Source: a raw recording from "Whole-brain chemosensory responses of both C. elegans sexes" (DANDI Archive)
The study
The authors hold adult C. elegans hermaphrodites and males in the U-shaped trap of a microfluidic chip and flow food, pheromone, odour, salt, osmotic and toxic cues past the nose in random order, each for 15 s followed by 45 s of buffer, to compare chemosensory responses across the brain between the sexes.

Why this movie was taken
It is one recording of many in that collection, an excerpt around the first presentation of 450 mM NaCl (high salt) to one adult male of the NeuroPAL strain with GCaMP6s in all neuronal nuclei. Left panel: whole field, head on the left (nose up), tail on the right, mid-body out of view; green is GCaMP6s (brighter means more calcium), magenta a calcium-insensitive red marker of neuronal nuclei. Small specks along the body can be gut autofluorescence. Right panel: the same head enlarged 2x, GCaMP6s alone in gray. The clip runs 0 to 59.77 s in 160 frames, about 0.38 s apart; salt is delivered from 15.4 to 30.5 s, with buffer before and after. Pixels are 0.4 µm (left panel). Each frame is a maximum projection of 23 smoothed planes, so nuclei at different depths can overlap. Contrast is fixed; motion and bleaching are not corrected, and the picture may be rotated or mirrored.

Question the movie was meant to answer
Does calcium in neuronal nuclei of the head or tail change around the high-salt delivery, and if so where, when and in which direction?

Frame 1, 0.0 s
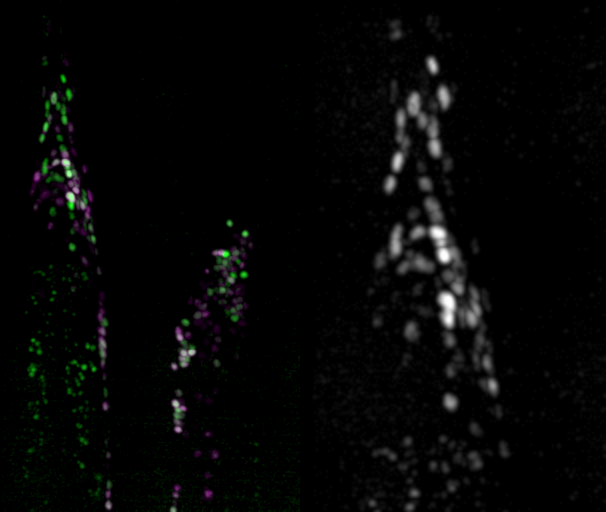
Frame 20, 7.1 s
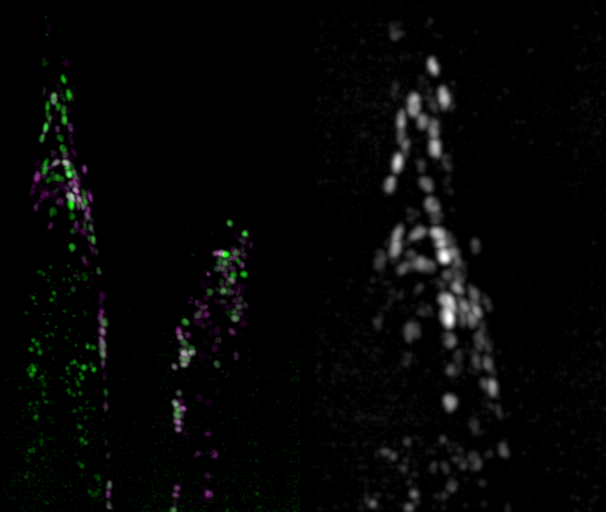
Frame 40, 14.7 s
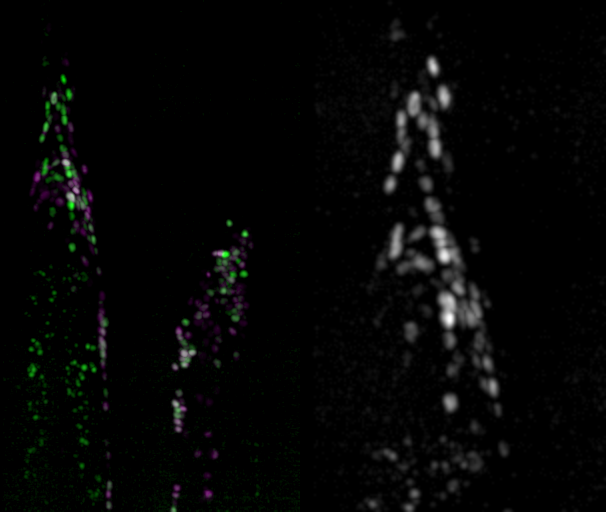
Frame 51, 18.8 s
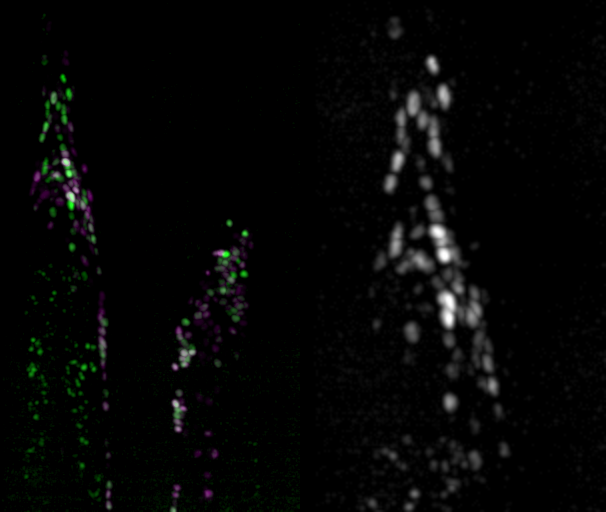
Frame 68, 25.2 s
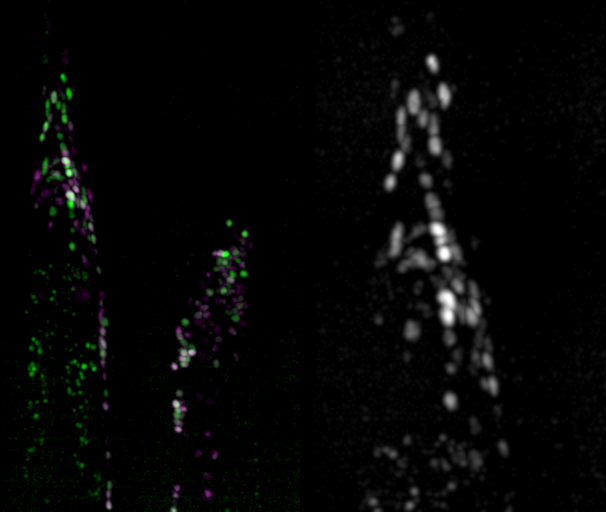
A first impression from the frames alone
The marker listed as calcium-insensitive behaves like an activity signal, often with larger fractional changes than GCaMP6s. Seen, from my earlier notes: the marker rises about eightfold in the mid-ring neuron at salt onset while GCaMP rises by just over half, and it falls, rebounds and swings with the other dynamic neurons. Nuclei behind the ring appear in the marker after about 36 s with almost no GCaMP. Most snout nuclei, strong in the GCaMP signal, hardly change. Inference: the two signals may be exchanged, or calcium-dependent light may leak into the marker. Against a simple exchange, the probable gut specks appear almost only in the signal called GCaMP, and gut autofluorescence is usually strong in green. This decides whether any response here can be read as calcium.

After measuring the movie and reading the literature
Movie's colour labels appear swapped: magenta reports calcium
In all six worm recordings opened, the colour labelled as a steady marker carries most of the nerve-cell activity, while the colour labelled as the calcium sensor is mostly steady with a faint copy of it, so the two labels were probably exchanged.

The tests that would settle this, reading channel order and wavelength in the raw volumes and tracing nuclei in 3D, could not be run, and the record leaves those fields blank. What follows rests on projected pictures of six worms.

The first reader noticed that the marker described as calcium-insensitive behaves like an activity signal. It does. In this male's mid-ring neuron, magenta climbs 8.1-fold within seconds of salt arrival and halves by 26 s, like a calcium transient; green follows but rises only 1.75-fold. A snout nucleus bright in green is flat and almost absent from magenta. Drift is at most about 2 pixels, and the colours correlate within a nucleus (median 0.72) but not between nuclei (0.07).

Which colour leaks into which? If green were the sensor and spilled into the marker, nuclei bright in green should be bright in magenta; 224 of 277 miss the prediction by more than twofold. Nor should the marker respond proportionally more than the sensor; yet it does in 54 of 72 nuclei chosen only because green changed, and in 57 of 71 isolated nuclei. The reverse account fits better: green is a steady label plus a small share of magenta, with a median of 0.068-0.082 in all six worms, as optical crosstalk would give.

The fit is imperfect. Within a worm the share varies two- to threefold. Green is lower than this crosstalk predicts in 61 of 240 magenta-bright nuclei; 43 of these lie near the display floor, the rest are unexplained. Six of 72 green changes do not follow magenta, and 18 of 72 are proportionally larger in green. Maximum projection, which takes each colour's brightest depth separately, could produce such exceptions, but is unlikely to produce the shared pattern. Stimulus-timed magenta steps are clear for salt here and isoamyl alcohol, not for food. Gut specks, mainly green in this movie, point the other way, and the literature on red gut light is divided.

I judge an exchange of labels about 90% likely. Seen: magenta carries most of the activity. Inferred: that it is GCaMP6s, what green is, and where the error arose. The nearest opened paper, on red photoconverted GCaMP, reports smaller red responses, not larger. The source paper was not found, so its own analysis is untouched by this. Nothing biological is new; the practical consequence is that salt responses in these six movies should be read from magenta until the channel order is checked.

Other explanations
- Labels right, GCaMP leaks into the marker: against it, 224/277 green-bright nuclei lack the required magenta and magenta has the larger fractional change in 54/72 green-selected nuclei. About 0.03.
- Photoconverted (red) GCaMP in the marker: it responds with reduced amplitude, whereas magenta amplitude is usually larger here. About 0.01.
- Motion, focus or maximum projection: overlap of nuclei at different depths can hide green changes under a bright static nucleus, and probably produces some of the slope spread and exceptions. It was not tested in 3D. As the whole cause it is unlikely: drift is small, isolated nuclei show the same (57/71), and different nuclei correlate poorly. About 0.02.
- Display gamma, floor or saturation: traces linearised, near-ceiling nuclei excluded, second panel agrees; the floor distorts dim nuclei. About 0.01.
- Magenta is a calcium-sensitive channel but green is another NeuroPAL colour rather than the intended reference: a variant of mislabelling, untested, included in the 0.9.
- Other or mixed: about 0.03.

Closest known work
Nearest opened: PMC4575167: GCaMP can turn red and keep calcium responses, of reduced size (GCaMP3: 90% vs 220% dF/F). Same: calcium signal in a red channel; differs: here the supposed marker usually has the larger response.
- PMC9518861 (opened, a check, no match for bleed/crosstalk/spectral; abstract): two-channel imaging takes the activity-independent channel to hold no neural signal. Same design, does not address an exchange in the passages searched.
- PMC11228852 (opened): NeuroPAL + GCaMP6s strain segmented on tagRFP-T, with cyOFP and mNeptune present. Suggests what the reference could be.
- PMC4931842 (opened) and PMC11708769 (opened): gut autofluorescence in green and red; weak and variable at 561 nm in the second.
- The original NeuroPAL paper was not reachable (id from memory).
What is left as new: nothing biological; only a probable labelling error in these six movies.

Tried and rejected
- Fractional range over all head nuclei: 23 of 45 favour magenta; not discriminating by itself.
- My first claim that no nucleus changes in green alone: it depended on a strict flatness cut (magenta <15%; 0 cases). With a plain correlation test, 6 of 72 green changes do not co-vary, so the claim is dropped.
- "Green-only" nuclei of a check: many sit at the green floor and follow magenta at slope 0.04-0.07, but not all (one m1 tail nucleus has correlation -0.20).
- Explaining every failure of the reverse leak by the display floor: 43 of 61 fit, 18 do not.
- The record as a source of channel order.

